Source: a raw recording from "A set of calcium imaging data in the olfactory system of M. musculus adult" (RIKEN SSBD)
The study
In vivo two-photon GCaMP imaging of the adult mouse olfactory system, from sensory neurons to mitral/tufted (M/T) cells, comparing activity during nasal airflow and during odors at several dilutions.

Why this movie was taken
It is one trial of a concentration series (amyl acetate and ethyl hexanoate at several dilutions, plus blanks) in a tracheotomized mouse. Odor here: amyl acetate 1:300, inferred from the file label. GCaMP3 (brighter when calcium rises) is imaged in olfactory bulb M/T cells, inferred to be dendrites in glomeruli. Artificial sniffing, one cycle per 0.6 s (inferred). Both panels show the same 445 x 24 µm strip, 0.66 µm per pixel. Top: fluorescence, fixed contrast, lightly smoothed. Bottom: dF/F against the mean of 48-53 s, 4 µm blur: black no change, red +30%, yellow +80%, white +150% or more, blue -25%, cyan -50%. 206 frames, 0.107 s apart, each the mean of 3 scans, covering 48.0-69.9 s of a 73 s recording. Stimulus times are not recorded; odor onset at about 55 s is inferred from sampled trials of the series, and the offset is unknown. No motion or bleaching correction; detector offset not subtracted. The trial was not chosen for what it shows.

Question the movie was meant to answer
Does M/T-cell calcium signal change during the trial, and if so when, where in the strip, in which direction, and with what relation to the sniff cycle?

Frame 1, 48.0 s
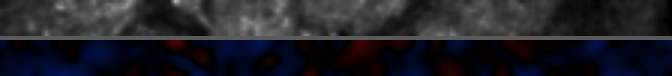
The strip crosses the olfactory bulb's input layer, where each glomerulus gathers the axons of sensory neurons expressing one odorant receptor and passes their glutamate signal to the apical dendritic tufts of its own mitral and tufted (M/T) cells. GCaMP3 in those cells probably reports calcium entering the tufts through synaptic receptors and voltage-gated channels. Several brighter, finely textured territories, roughly 60-90 µm wide and separated by dim gaps, fit neighbouring glomeruli filled with labelled dendrites, although resting brightness reflects expression and density as well as calcium.

Periglomerular and short-axon cells inhibit these tufts and sensory terminals, so in other bulb recordings odors excite some glomeruli and suppress others. Sensory neurons also respond to airflow itself, so the pump-driven sniff every 0.6 s could pace M/T activity without odor. Amyl acetate, expected near 55 s, will test which glomeruli its receptors drive and whether the response follows each sniff.

For now the M/T population is near its resting level: departures from the baseline mean are weak, of both signs, and scattered in patches smaller than a glomerulus. No glomerulus is active as a unit. The slight overall dip could be a trough of a sniff-linked rhythm or just noise; one frame cannot tell.

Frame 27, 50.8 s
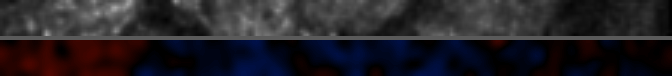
Before the expected odor, M/T tufts are already rhythmically active at the 0.6 s period of the artificial sniff, and neighbouring glomeruli take different phases of it. In the leftmost territory GCaMP3 rises as a unit by roughly 5-7% near 48.4, 49.0 and 50.8 s and falls as much in between. The second territory from the left, and the one to its right, crest about 0.25 s before it, so they are often high when the leftmost is low. A bright territory farther right barely cycles, by only about 1%.

Airflow probably excites the sensory terminals of each glomerulus with its own strength and latency, and local inhibition may delay or suppress some tufts; in other recordings, airflow-driven activity also differs between glomeruli (PMC13116878). Tissue pulsation or focus shift remains possible, but a change of phase at a glomerular border, and a near-silent territory in the same strip, favor neural activity. The near-rest state at 48.0 s was probably a crossover, with the leftmost tufts low while the others climbed through their mean.

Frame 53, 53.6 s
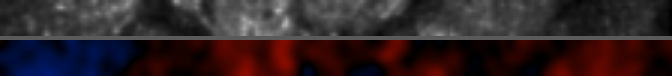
The M/T tufts keep cycling with no lasting rise, so the interval shows airflow-paced baseline activity and nothing that looks like an odor response. Placed on a 0.6 s cycle, the samples repeat well: the second territory and its right neighbour crest at 51.2, 51.7 and 53.6 s, the leftmost at 52.6 and 53.1 s, and at 52.2 s all are slightly low, because the leftmost is falling into its trough while the others are just leaving theirs. The territory farther right stays almost flat.

The leftmost tufts therefore peak about 0.25 s, or two fifths of a cycle, after their neighbours. Such a lag could come from sensory neurons slower to respond to airflow, or from early inhibition by periglomerular cells. The leftmost tufts reach +11%, their largest baseline crest, at 53.1 s and are below their mean by 53.5 s. GCaMP3 can follow a change of that speed, since its decay constant from high calcium is reported as about 0.15 s (PMC4429559), so a focus shift is not needed to explain it.

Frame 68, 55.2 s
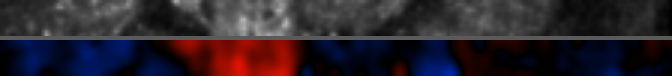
One glomerulus now breaks from the airflow rhythm, probably as amyl acetate reaches its receptors. Until 54.8 s the M/T tufts keep their baseline cycle: the leftmost territory is high at 53.8 and 54.4 s, the others mostly weakly high at 53.6 and 54.1 s. By 55.2 s the second territory from the left has risen as a unit, to roughly +20%, with a sharp edge against its right neighbour. This sample falls where that territory is normally only climbing through its mean, as at 48.0 and 52.2 s, so an ordinary sniff peak does not explain it.

Probably this glomerulus's sensory axons bind the ester and release glutamate, bringing calcium into its tufts. The mild dips in the leftmost and several other territories need no lateral inhibition; they are still the size of an ordinary trough or its recovery. A focus shift would be unlikely to stop at one glomerular border. A single sample near the inferred onset cannot yet show whether the rise lasts.

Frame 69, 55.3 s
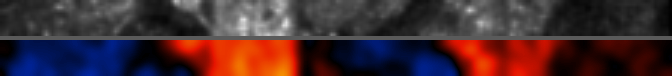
A second glomerulus joins the response, so amyl acetate is probably now driving at least two receptor channels. The first responder climbs from roughly +20% to +40% in one 0.1 s sample, which strengthens the odor reading. The M/T tufts of another territory, right of a quiet neighbour, go from baseline to roughly +25-30%. Their dendrites brighten without an obvious shift, which argues against tissue movement.

This sample falls near the normal airflow crest of the first responder, but its rise is several times larger than any earlier cycle, and the second responder had almost no airflow rhythm at all, so its response needs odor. Probably one inhalation carries odor to both sensory populations, and the second reaches threshold about 0.1 s later because its receptors bind the ester less strongly or its axons are activated more slowly.

The territory between them stays slightly low, near -3%, at a moment when it usually crests near +5%, which could hint at inhibition by periglomerular cells or at weakened sensory input. The leftmost tufts' dip still fits their usual trough.

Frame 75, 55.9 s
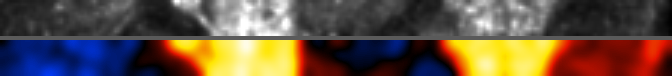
The amyl acetate response now builds over two sniffs, with different dynamics in the two driven glomeruli. The first responder's tufts climb almost without pause to roughly +100-110% by 55.7 s, then level off. A bright body whose slender process enters this glomerulus rises with it, probably a tufted cell soma and its dendrite. The second responder peaks near +45% at 55.4 s, sags by 55.6 s, then jumps to about +85-95% at 55.8-55.9 s, one sniff after its first rise.

Probably each inhalation delivers a new burst of sensory glutamate; the first glomerulus may receive longer-lasting input, or slow GCaMP3 may merge its bursts. The dim tissue beside the second responder gains about 20% with that second burst. In a blank trial of the same series it also rises near this time, without the second responder, so this is probably activation of its own and need not report the ester.

The leftmost tufts stay near -10% at 55.6 s, where their baseline peak belongs, so their dip is no longer explained by the usual trough. The quiet territory between the responders has also gone flat, within 3% of baseline through points where it should crest and dip. Amyl acetate therefore seems to weaken airflow drive in glomeruli it does not excite, by inhibition through periglomerular or short-axon cells or by reducing their sensory input.

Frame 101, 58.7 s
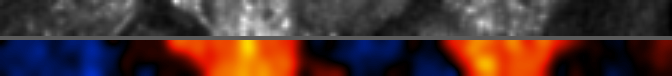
The two amyl acetate-driven glomeruli now part ways in their coupling to the sniff, although both adapt. The first responder's tufts peak near +125% at 56.2 s, hold about +105% until 57.0 s and then fall to about +50% by 58.7 s, together with the attached soma and with hardly any sniff rhythm. The second swings by 30-40 percentage points with each inhalation, its crests shrinking from about +100% at 56.4 s to +91% at 57.0 s and +75% at 57.6 and 58.2 s.

Those repeated peaks suggest odor is still arriving, so the decline in both is probably sensory adaptation, transmitter depletion or growing periglomerular inhibition. Input that outlasts each sniff, or a nearly saturated indicator, could smooth the first glomerulus.

The quiet territory between them has lost most of its airflow rhythm, to about a third of its pre-odor size, with its mean barely lowered. The leftmost tufts keep theirs at roughly 60% of its size around a mean near -7%, touching baseline only at 56.2 and 56.8 s. Lateral inhibition and reduced sensory glutamate both fit; in other recordings, suppressed M/T calcium nearly always came with suppressed glutamate input (PMC8059884). The leftmost also sags gradually in a blank trial, so only its abrupt early drop points to the ester.

The dim flank of the second responder follows each sniff with shrinking crests, from about +16% to +5%, while the second responder stays strong, so spilled light does not explain it.

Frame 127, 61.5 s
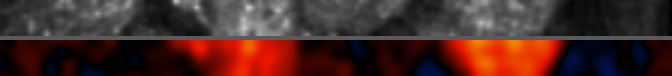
The first responder keeps adapting but recovers its sniff rhythm, while the second holds steady. The first responder's M/T tufts fade from crests near +58% at 58.9 s to +40% at 61.2 s, yet each inhalation now shows again, with troughs sinking to about +25% by 61.0 s; the attached soma follows, so that tufted cell's output is probably weaker but paced by the sniff. The second responder swings on every cycle between about +35-40% and +60-73%, highest at 60.1 s. Its sensory drive has therefore barely changed over these sniffs, odor is probably still present, and adaptation proceeds at a glomerulus-specific rate.

The quiet territory between them regains about three quarters of its pre-odor rhythm at its old timing, so airflow drive is again getting through, although its mean has not risen.

The leftmost tufts are lowest, near -14%, at 60.2 s, and crest only at -2 to -5% near 59.2, 60.4 and 61.0 s, against +5-10% before odor. Then, between 61.3 and 61.5 s, they rise from about -9% to just above baseline, at the point of the cycle where their peak is due. Their suppression may be starting to lift, but one positive sample is thin evidence.

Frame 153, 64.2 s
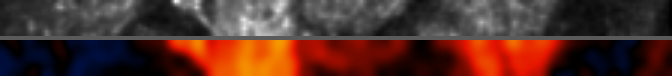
The whole strip changes state within about 0.4 s, as expected if amyl acetate delivery ends near 61.5 s. The leftmost M/T tufts crest at +8% by 61.6 s and +13% by 62.1 s, above their pre-odor crests of about +7%, so their suppression lifts and slightly overshoots. The quiet territory between the responders, which had been cycling within about 6% of baseline, jumps to +18% at 61.9 s and repeats that on every sniff. The first responder's tufts and attached soma swing together, the tufts between about +20-30% and +55%, twice their pre-odor swing.

The second responder does the opposite. It reaches about +60% at 61.9 and 62.4 s, then loses its sniff rhythm and declines to about +33% by 64.2 s. It had almost no airflow rhythm before odor, so its bursts probably needed fresh odor, and its slow fall may reflect odor leaving its receptors or prolonged dendritic depolarization.

The other three were airflow-paced beforehand, and their rhythms return at the earlier timing. Their bursts are therefore probably airflow responses, enlarged by rebound from inhibition or by sensitized sensory terminals, rather than new odor responses. Neither the first responder nor the quiet territory makes a comparable step in a blank trial. Without a recorded stimulus time, the offset remains an inference.

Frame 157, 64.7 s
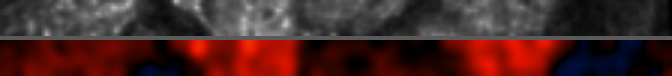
The M/T tufts pass through much of one sniff cycle here, in samples close enough to show the order of activation directly. The first responder and the quiet territory beside it crest together at 64.3 s, near +58% and +22%, and fall to about +22% and +5% in the last sample. The leftmost tufts are still slightly low at that crest, turn positive one sample later and peak near +14% at 64.5-64.6 s. This supports the earlier inference that they trail by 0.2-0.3 s, probably through slower airflow drive or early inhibition.

The leftmost peak returns at its pre-odor cycle point and is larger than most pre-odor crests, so it is now mildly enhanced rather than suppressed. The first responder and the quiet territory also swing more widely than before odor, which fits heightened responsiveness to airflow.

The second responder barely follows this sniff, easing from roughly +30% to +25%. Slow odor clearance from its receptors, or prolonged depolarization of its tufts, could explain that. Its steadiness beside such large swings makes movement of the whole strip an unlikely cause of them.

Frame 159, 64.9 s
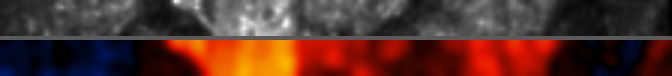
The next inhalation drives a new burst in the first responder, while the leftmost glomerulus enters its trough. The first responder's M/T tufts climb from about +22% to +39% and then +56% in two samples, one 0.6 s cycle after their 64.3 s crest, and the attached soma rises with them. The quiet territory beside it follows again, from roughly +5% to +21%. Both rises exceed their pre-odor airflow peaks at the same point of the cycle, so heightened airflow responsiveness probably adds to the drive, though lingering odor could contribute to the first responder.

The leftmost tufts fall from about +11% through baseline to -4%, which fits their later peak and perhaps inhibition recruited by the new inhalation.

The second responder stays near +25% through this upswing. Fresh odor made it burst with every sniff earlier, so its silence here suggests that little new odor is arriving, and its steadiness argues against a uniform brightness artefact across the strip.

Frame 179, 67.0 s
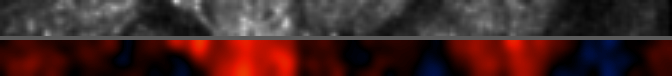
The M/T tufts settle into a late state in which the first responder still bursts with every inhalation while the second runs down with little sniff rhythm. On the 0.6 s cycle, the first responder's tufts crest near +53-58% at 64.9, 65.5 and 66.7 s and drop to about +25-30% at 65.3, 65.8 and 67.0 s, with the attached soma following. These crests barely decline, so each sniff probably still evokes substantial glutamate release. The timing is that of its pre-odor airflow rhythm at about twice the swing, which favors sensitized airflow drive over odor newly inhaled, although slow receptor unbinding could hold up its raised mean.

The second responder eases from roughly +25% to +18% over 2 s. That is slower than GCaMP3 clearance, so weak tonic input or prolonged dendritic depolarization probably slows its return; in other recordings, glutamate input to some glomeruli also returns slowly after odor offset (PMC8059884).

The quiet territory keeps the first responder's timing and crests near +17-22%, well above its pre-odor rhythm. The leftmost tufts dip only to about -4% at 64.9 and 66.7 s and crest near +10% between, consistent with their delayed baseline rhythm and no renewed suppression.

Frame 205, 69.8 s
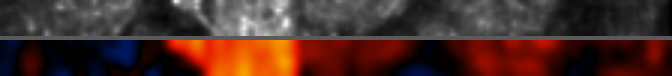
By the end, the first responder is still strongly paced by each inhalation, about 15 s after the inferred odor onset. Its M/T tufts crest near +55% at 68.0 s, fall to about +20% at 68.8 s and recover to +50% by 69.8 s, and the attached soma follows. Crests and troughs keep their places in the 0.6 s cycle, so glutamate release is probably still being renewed with each sniff, most simply by heightened airflow drive; even the troughs stay above the pre-odor level, which could reflect odor remnants or lasting depolarization.

The second responder levels off near +15-20%, with little rhythm. Its slow decline has nearly stalled, favoring weak tonic input or sustained dendritic depolarization, though baseline drift is possible.

The quiet territory again reaches about +21% at 67.3 s and +17% at 68.0 s, so its enlarged airflow response persists. The leftmost tufts alternate from about -4% at 68.0 s to +9% at 68.8 s, their pre-odor rhythm. Amyl acetate therefore leaves changes not only in its two responders but also in a glomerulus it never excited, while the leftmost has returned to normal.

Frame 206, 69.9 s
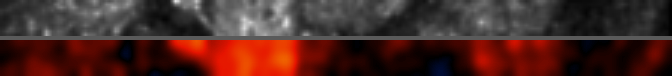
The M/T tufts end the movie by handing activity from one group of glomeruli to another within a single sniff. In 0.1 s the first responder's tufts fall from about +50% to +37% and the quiet territory beside it from roughly +13% to +7%, while the leftmost tufts go from just below baseline to about +8%. At 64.5 s, the same point of the 0.6 s cycle, the leftmost tufts were also positive as the others fell. Their lag therefore persists after suppression has lifted, so it probably belongs to their airflow input or local inhibition. Opposite changes in the same sample argue against a uniform brightness artefact, though not against uneven focus shift.

The second responder stays near +15%, again largely uncoupled from the sniff, as it was before odor.

Over the trial, amyl acetate probably excited two glomeruli strongly, silenced the airflow rhythm of the quiet territory between them and held the leftmost low, with a rebound in both of these once odor probably ended. Neither responder has returned to baseline. Without stimulus times, lingering odor cannot be fully separated from a lasting circuit change, but the second responder's lack of bursts suggests that little fresh odor is arriving.

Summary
In each glomerulus, sensory axons carrying one receptor type excite the tufts of its own mitral/tufted (M/T) cells, while local interneurons inhibit them. From 48 to 54.8 s most M/T tufts cycled by 5-10%, probably paced by the 0.6 s artificial sniff, with the leftmost glomerulus peaking about 0.25 s after its neighbours and the later second responder almost flat. At 55.2 s the second territory from the left rose as a unit, and a glomerulus farther right joined at 55.3 s; amyl acetate probably drove both through their sensory axons. The first peaked near +125% at 56.2 s with hardly any sniff rhythm, then adapted. The second burst with every sniff, its crests falling from +100% to about +70%. Meanwhile the territory between them lost most of its airflow rhythm and the leftmost fell to about -8% on average. Between 61.4 and 61.9 s the strip switched, probably at odor offset: the leftmost and the middle territory rebounded above their earlier rhythm, the first responder's sniff swings grew to twice their pre-odor size, and the second lost its rhythm and ran down to about +15-20%. Neither responder was back at baseline at 69.9 s.

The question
Yes: M/T calcium signal changes, and the movie answers most of the question clearly. Two glomeruli increase from 55.2-55.3 s, with sharp territorial borders (55.2, 55.9, 61.5 s). The leftmost shows a smaller decrease from 55.3 to about 61.4 s. The territory between the responders loses its rhythm from 55.2 s, partly recovers it from about 59 s, and shows enlarged sniff-timed rises of +17-22% from 61.9 s. Sniff coupling is present before odor everywhere except in the second responder, which follows the sniff only from 55.3 to about 62.4 s; the first responder follows it most strongly late. The answer is partial on cause: odor and sniff times are not recorded, so onset, offset and phase are inferred. In the blank trial of the series the two responders show no odor-like response and the middle territory keeps its rhythm, so those changes are tied to odor. The leftmost glomerulus also sags in the blank, though more gradually, and the dim flank rises there even more strongly than here, so neither is specific to amyl acetate. Sideways tissue movement with the sniff is far too small to make the swings; a focus shift is not excluded, but the second responder's flat baseline argues against it.

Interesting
First, the two responders differ in what drives them: the second bursts only while odor is probably present, whereas the first has an airflow rhythm that is hidden at its odor peak and returns doubled. Strong, long-lasting input could smooth the first response, and sensitized airflow drive could enlarge its later swings. I am confident of the difference, which recurs at amyl acetate 1:900, not of the cause. Imaging sensory terminals and M/T tufts together, with recorded odor concentration, would test it.

Second, the middle territory is silenced during odor and rebounds after it, without ever being excited. The same happens at 1:100 and 1:900 and with ethyl hexanoate, but not in the blank, so I am fairly confident it is odor-dependent. Lateral inhibition with rebound, or odor reducing its sensory neurons' airflow response, could produce it; elsewhere, suppressed M/T calcium nearly always came with suppressed glutamate input (PMC8059884). Imaging glutamate onto these tufts while blocking GABA receptors locally would separate the two.

Third, the leftmost glomerulus lags its neighbours before odor, during suppression and again at 64.3-64.9 and 69.9 s. Slow airflow drive or early inhibition could produce this. The lag is sure within this trial. Varying pump rate and imaging a calcium-independent reference label would test the cause and exclude focus shift.

